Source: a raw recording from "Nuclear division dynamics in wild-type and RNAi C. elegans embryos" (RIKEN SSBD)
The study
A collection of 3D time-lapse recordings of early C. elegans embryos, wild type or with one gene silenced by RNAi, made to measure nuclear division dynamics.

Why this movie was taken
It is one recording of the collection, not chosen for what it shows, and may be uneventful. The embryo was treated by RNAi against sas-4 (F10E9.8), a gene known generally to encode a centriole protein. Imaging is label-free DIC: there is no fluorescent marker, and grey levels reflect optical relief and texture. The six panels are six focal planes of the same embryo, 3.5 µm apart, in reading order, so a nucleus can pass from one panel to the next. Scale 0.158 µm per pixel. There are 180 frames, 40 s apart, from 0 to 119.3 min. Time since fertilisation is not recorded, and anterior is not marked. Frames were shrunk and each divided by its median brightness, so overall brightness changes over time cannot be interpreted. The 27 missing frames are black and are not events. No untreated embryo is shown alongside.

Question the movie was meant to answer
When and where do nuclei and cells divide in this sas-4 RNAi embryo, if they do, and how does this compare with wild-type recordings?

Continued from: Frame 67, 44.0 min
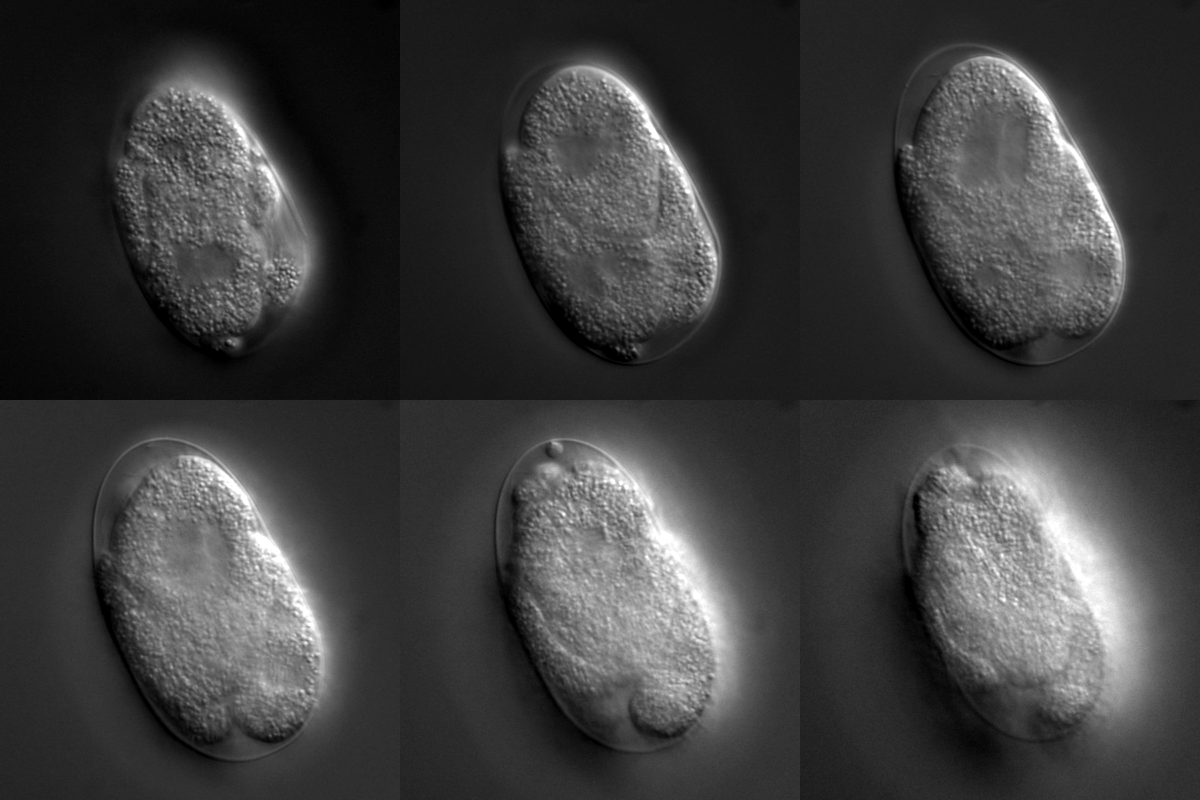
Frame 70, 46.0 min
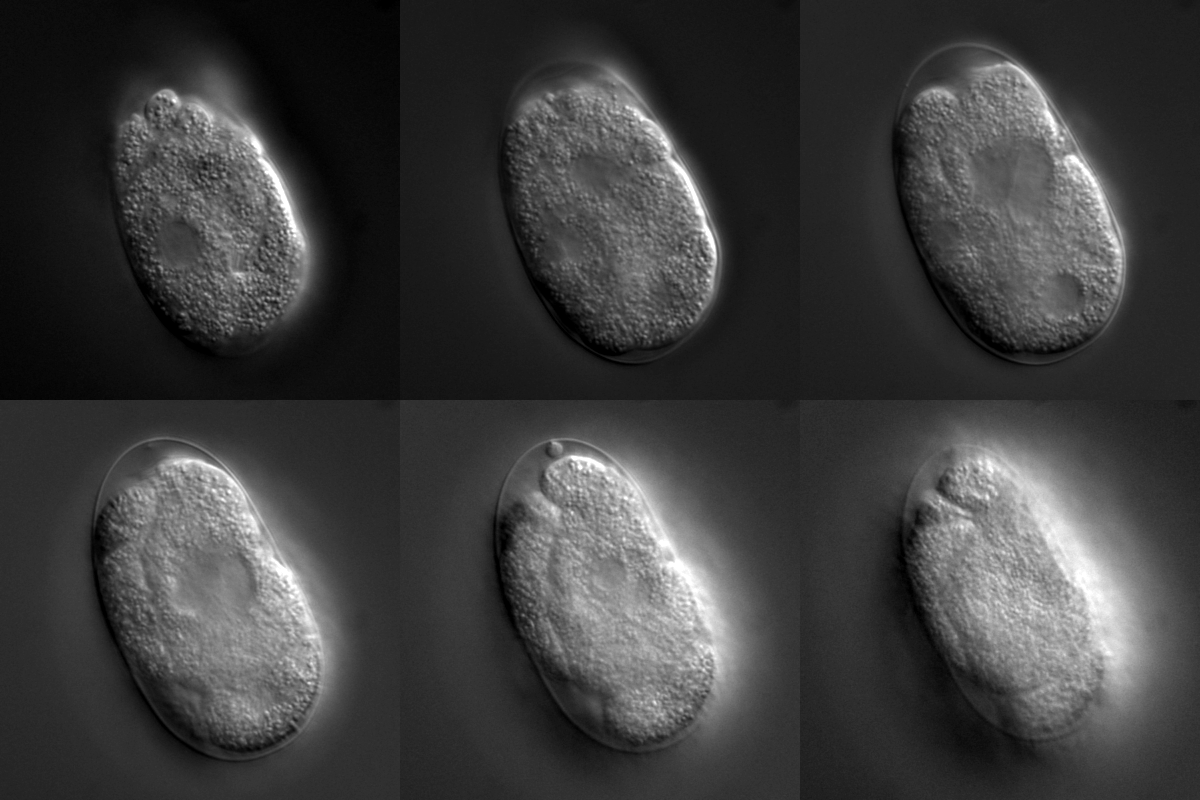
P1 has put nuclei in two separate places, whereas AB is again furrowing around a single nuclear mass. In P1, one nucleus sharpens near the upper surface and another rounds up by 45.3 min in the former posterior lobe, two planes deeper and across the cell. Such wide separation favours a bipolar spindle this time over a monopolar one, perhaps because residual SAS-4 allowed a late centriole duplication; DIC cannot show whether the chromosomes were shared equally. The posterior cleft flattens meanwhile, so P1 may have divided, with its daughters now pressed together, or its furrow may be regressing to leave one binucleate cell. I see no continuous boundary to decide.

AB's large nucleus widens and keeps fine internal partitions, now favouring a re-forming, lobed nucleus over chromosome plates. Lobes swell at the anterior end, with a cleft deepening from 44.7 to 46.0 min, but none contains a visible nucleus. They do not all belong to AB: the flank lobe tops a strip of cytoplasm that runs back to P1, and its tip advances roughly 9 µm along AB in two minutes, so part of P1 is probably creeping forward over AB. AB's own cytokinesis still seems uncoupled from chromosome separation.

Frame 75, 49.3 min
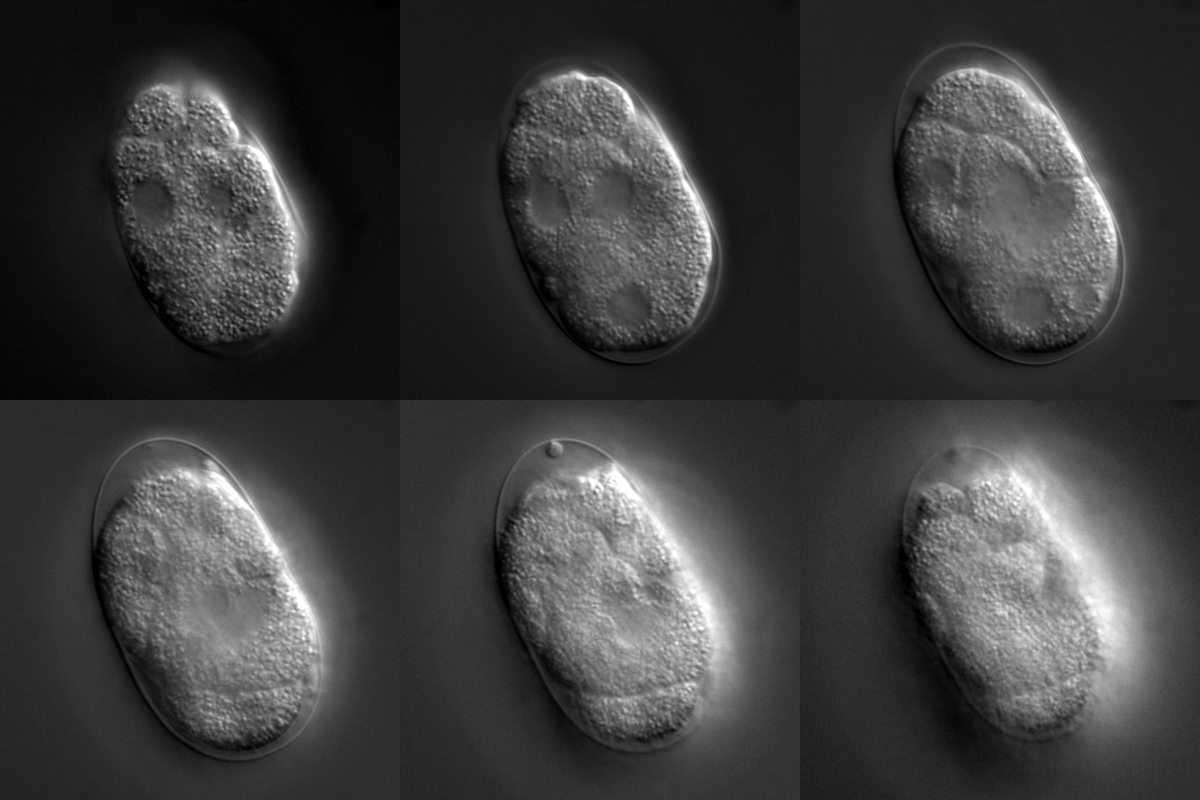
AB is cutting off an anterior piece of cytoplasm without giving it a visible nucleus. Between 46.7 and 48.0 min the small anterior blebs coalesce into larger lobes, and a boundary forms beneath them. By 49.3 min this boundary arcs across the embryo in several planes, over both AB and the flank part of P1, so the piece may include some P1 cytoplasm. AB's large nucleus has shifted posteriorly, staying behind the cut. It spans at least three planes and looks lobed; a smooth disc above it may be one of its lobes or a separate nucleus. Furrowing therefore still seems uncoupled from chromosome separation, probably reflecting another failed bipolar spindle, but this cut could regress like the last.

P1's upper nucleus has moved anteriorly alongside AB's, with a lengthwise partition between the two cells in a middle plane, while its other nucleus stays posterior. A transverse boundary becomes clear in the deeper planes from about 46.7 min, but AB lies on its anterior side, so it is the AB-P1 interface and not a wall between P1's nuclei. Whether P1 has divided or is one binucleate cell bent around AB remains undecided.

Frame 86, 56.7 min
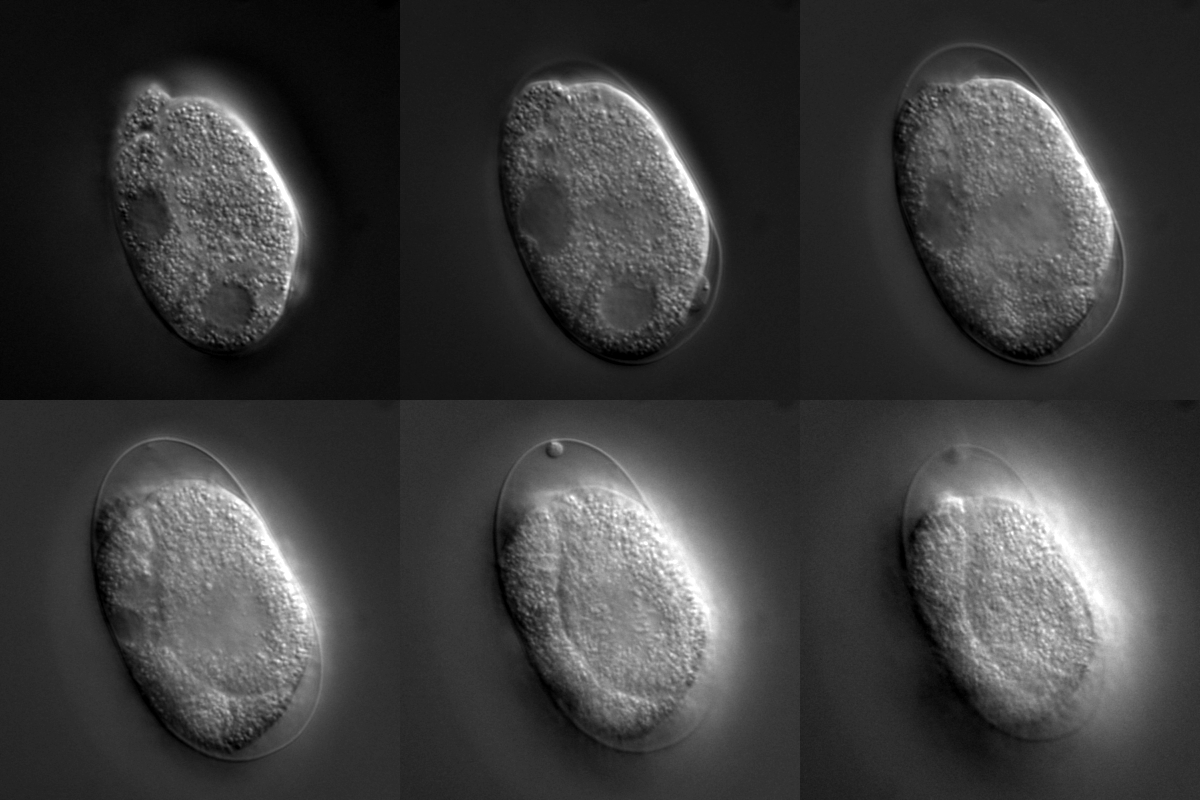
AB has failed cytokinesis again and is entering mitosis once more, its third since the two-cell stage, still as one undivided cell. The boundary cutting off the anterior cytoplasm is clear through 53.3 min, weakens at 54.0 min and is gone by 56.7 min, so most or all of that piece has probably fused back into AB. Meanwhile AB's lobes fill out into one large smooth nucleus, and the disc above it fades into the same mass, favouring a lobe over a separate nucleus. By 56.7 min its outline has dissolved into a diffuse clear zone, roughly 20 minutes after its last breakdown. The earlier interval was about 13 minutes, so the cycle runs on but has slowed.

P1's two nuclei remain sharp, so AB still leads. P1 forms a continuous crescent around AB's side and posterior, with no partition visible between its nuclei, so it is more likely one binucleate cell whose furrow regressed than two cells. Smaller smooth compartments lie against the lateral nucleus in the middle planes, which suggests that its chromosomes were not gathered evenly.

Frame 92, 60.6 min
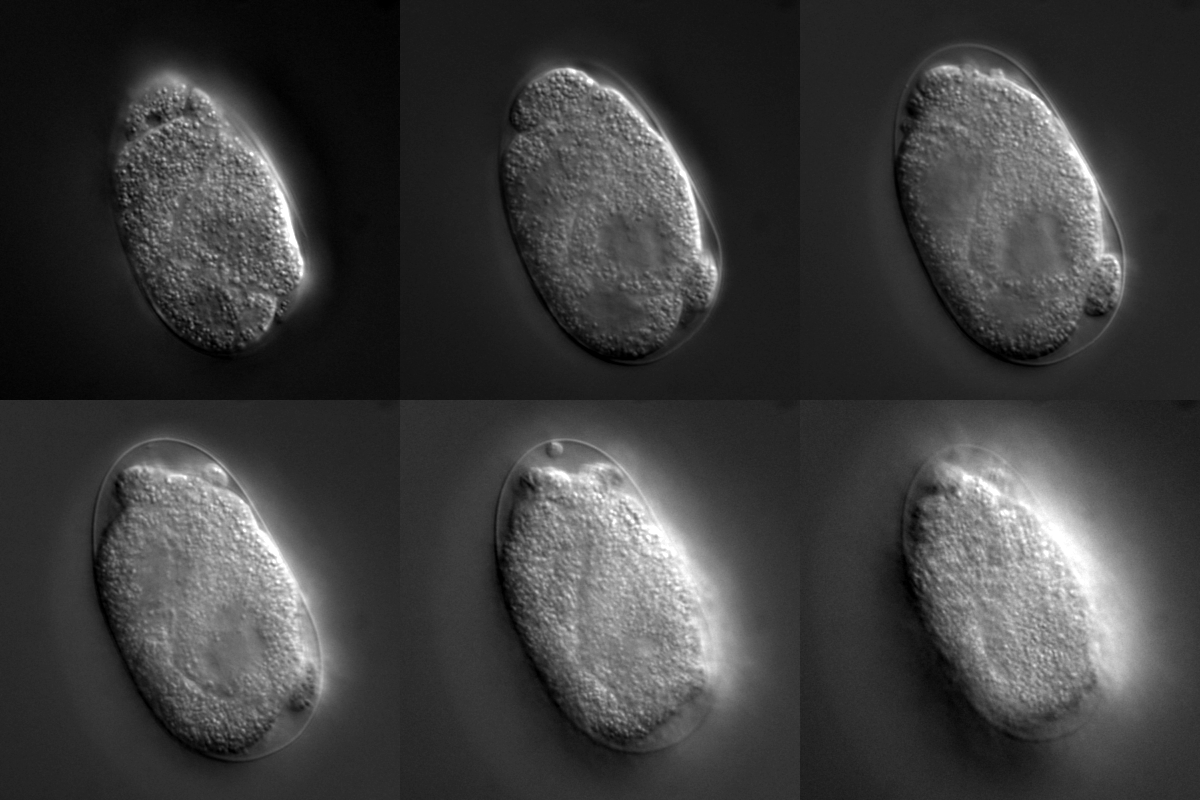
AB is becoming contractile again around one undivided chromosome region, while both P1-derived nuclei follow it into mitosis. AB's diffuse clear zone shifts posteriorly and toward the upper planes, and by 60.6 min it is more compact, with a mottled interior. This fits late mitosis or the start of nuclear re-formation; I see no two separating sets. From 59.3 min lobes swell at the embryo's anterior end, and a granular bleb grows on its side near the posterior AB-P1 junction. No lobe has a visible nucleus, so cortical contraction again seems independent of chromosome separation, though which cell makes each lobe is unclear.

The lateral P1-derived nucleus blurs from about 58 min, whereas the posterior one stays distinct until about 59.3 min and is diffuse by 60.6 min. This slight lag resembles wild-type EMS dividing before P2. It does not require two cells, however: P1's crescent still looks continuous from one nucleus to the other, so uneven mitotic entry within a binucleate P1 is the likelier reading.

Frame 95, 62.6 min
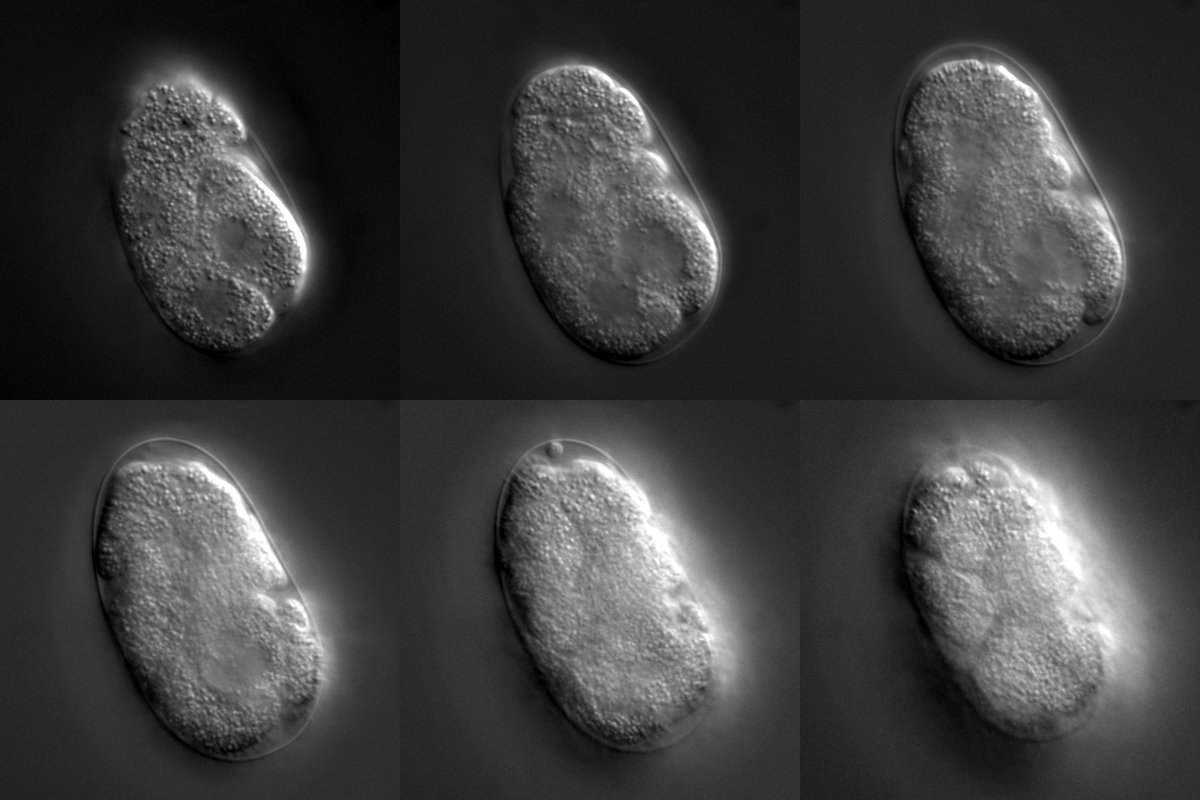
AB is cleaving strongly for a third time, and its visible chromosome region again lies on one side of the cut. A notch in AB's flank appears in the upper plane at 61.3 min and deepens until, by 62.6 min, it indents several planes. Behind it, a rounded posterior lobe swells against the shell and holds the single large clear zone; the anterior lobes show no nucleus I can confidently assign to AB. This fits mitotic exit, when cortical actomyosin contractility normally rises, again without visible separation of chromosomes. The granular flank bleb largely flattens as this lobe expands, so it was probably a transient protrusion.

The posterior P1-derived clear zone extends to the uppermost plane, where a curved boundary now sharply separates its lobe from AB's. The lateral zone looks patchier and spreads anteriorly, possibly elongating, but I cannot resolve two sets. New clefts also cross the lowest plane, so contraction may involve P1-derived cytoplasm too. Whether P1 is one cell or two remains open.

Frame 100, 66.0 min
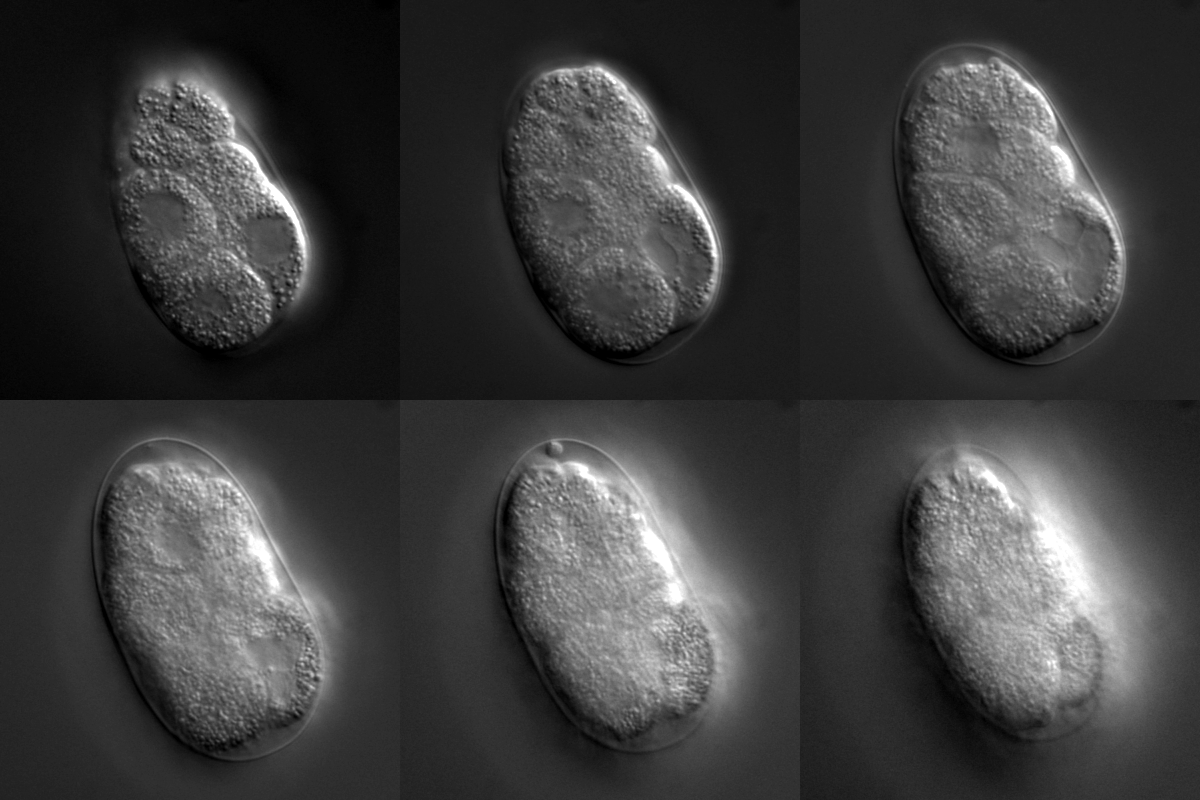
The lateral P1-derived nucleus has probably divided in two, and the P1 lineage is becoming properly partitioned. Its zone was spreading anteriorly at 62.6 min. By 66.0 min a sharp nucleus occupies the lateral cell in the upper planes, and another clear zone lies anteriorly in the middle planes, with a curved boundary between them from about 64 min. This favours a bipolar spindle, as expected if P1's descendants had regained two functional centrosomes, though I cannot exclude AB as the source of the anterior zone.

From 65.3 min an arc-shaped boundary also separates the lateral cell from the posterior one. Their cytoplasm was still continuous in the upper planes at 64.6 min, so this wall is probably new: P1 had stayed binucleate and is only now being cut between its nuclei. The posterior cell's clear zone remains broad and single.

AB behaves differently: its posterior lobe bulges into the deeper planes, and its clear zone resolves into several smooth compartments. These probably reflect envelopes re-forming around scattered chromosomes after another failed bipolar mitosis. The flank notch persists, so AB's anterior cytoplasm remains pinched from the lobe that holds its chromosomes.

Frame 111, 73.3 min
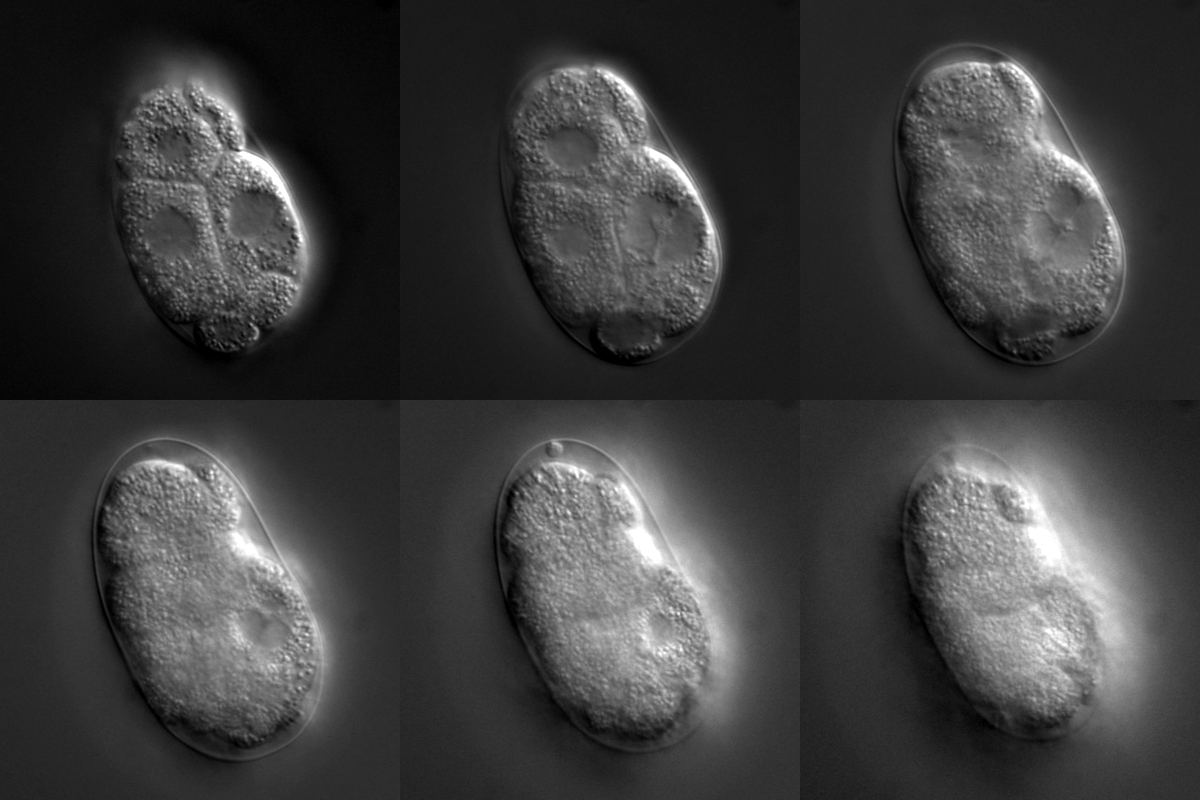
The lateral P1-derived cell has most likely completed a bipolar division, this lineage's clearest sign of recovered spindle function. Its anterior clear zone rounds into a single nucleus and rises into the upper planes by 73.3 min, while its sister nucleus stays lateral. The boundary between them becomes straight and sharp. The cell probably had two working centrosomes; DIC cannot show whether the chromosomes were shared equally.

AB is left smaller. Its third cut does not reverse: by about 72 min a boundary in the upper planes closes from the flank notch, leaving AB's chromosomes in the posterior lobe, while much of the anterior cytoplasm AB used to occupy now surrounds the anterior nucleus. That cytoplasm may have fused with the lateral cell's anterior daughter, or, less likely, AB supplied the anterior nucleus itself. AB's own compartments enlarge into one very broad mass crossed by fine partitions and spanning about five planes, suggesting several abutting envelopes around polyploid, unevenly gathered chromosomes.

The posterior P1-derived cell contracts after AB and its neighbour. From 69.3 min it withdraws from the upper planes, letting AB and the lateral cell meet along a lengthening interface, and by 73.3 min only a small cap holding a smooth zone remains there at the posterior tip. This could be unequal cytokinesis, as in wild-type P2, but I cannot identify a second daughter nucleus, so failed division remains possible.

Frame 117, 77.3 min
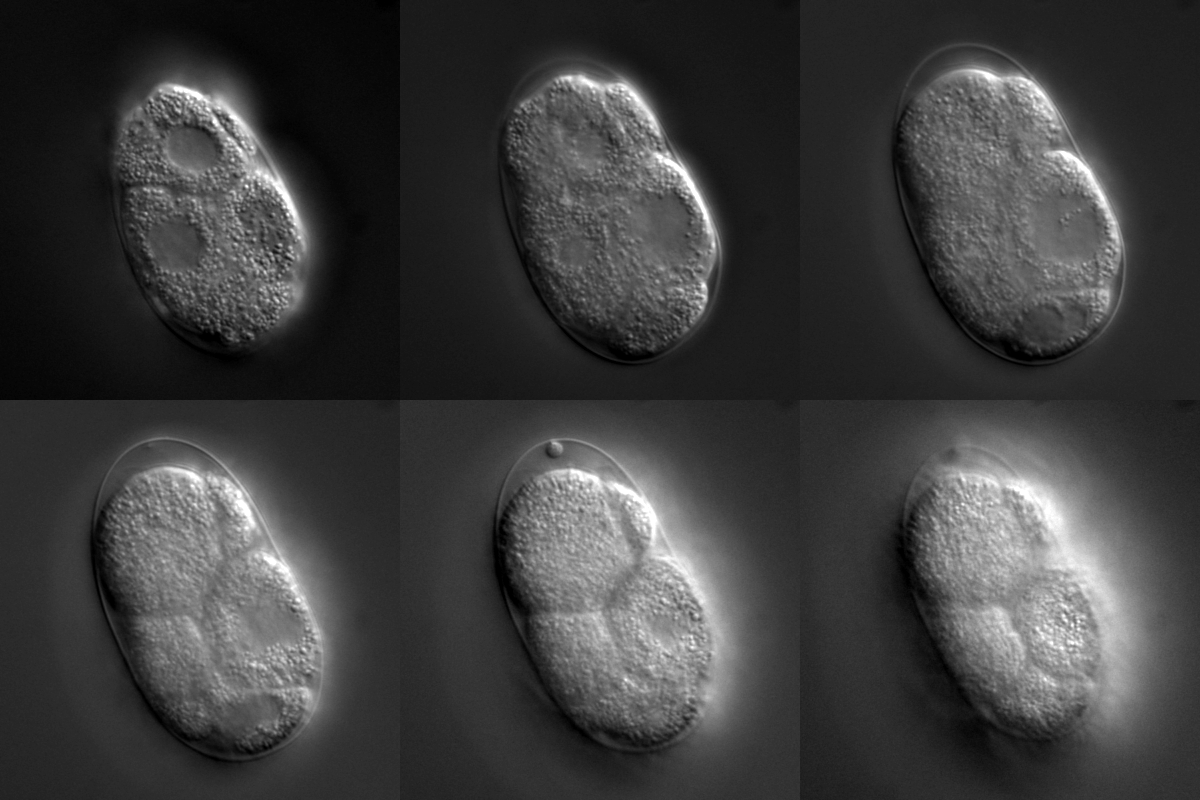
The embryo is settling into interphase after the last round of divisions, while AB is probably preparing for yet another mitosis. AB is now a compact cell bounded on all sides in the middle planes, with roughly 40% of the cross-section it had at 58 min, so its last cleavage did remove cytoplasm, without a matching division of its chromosomes. Its nucleus sinks out of the uppermost plane between 74.6 and 76.6 min, and its partitions fade, leaving one smooth region with a less distinct edge by 77.3 min. The same smoothing preceded its previous breakdown about 20 minutes ago, so prophase is likely, but breakdown is not yet clear.

The two lateral-cell daughters keep sharp nuclei. The transverse boundary now clear in the deeper planes, meeting AB in a Y, is probably the continuation of theirs, supporting completed cytokinesis.

The posterior P1-derived cell re-forms one elongated, possibly lobed nucleus as its cap shifts from the tip in the upper planes into the middle planes beneath AB, with a straight boundary separating them. I still find no separate sister nucleus, which now favours failed division over unequal cleavage, although one could be hidden. An anterior side lobe also stays sharply bounded, without a visible nucleus; it may be a fragment of AB, but its parent cell is uncertain.

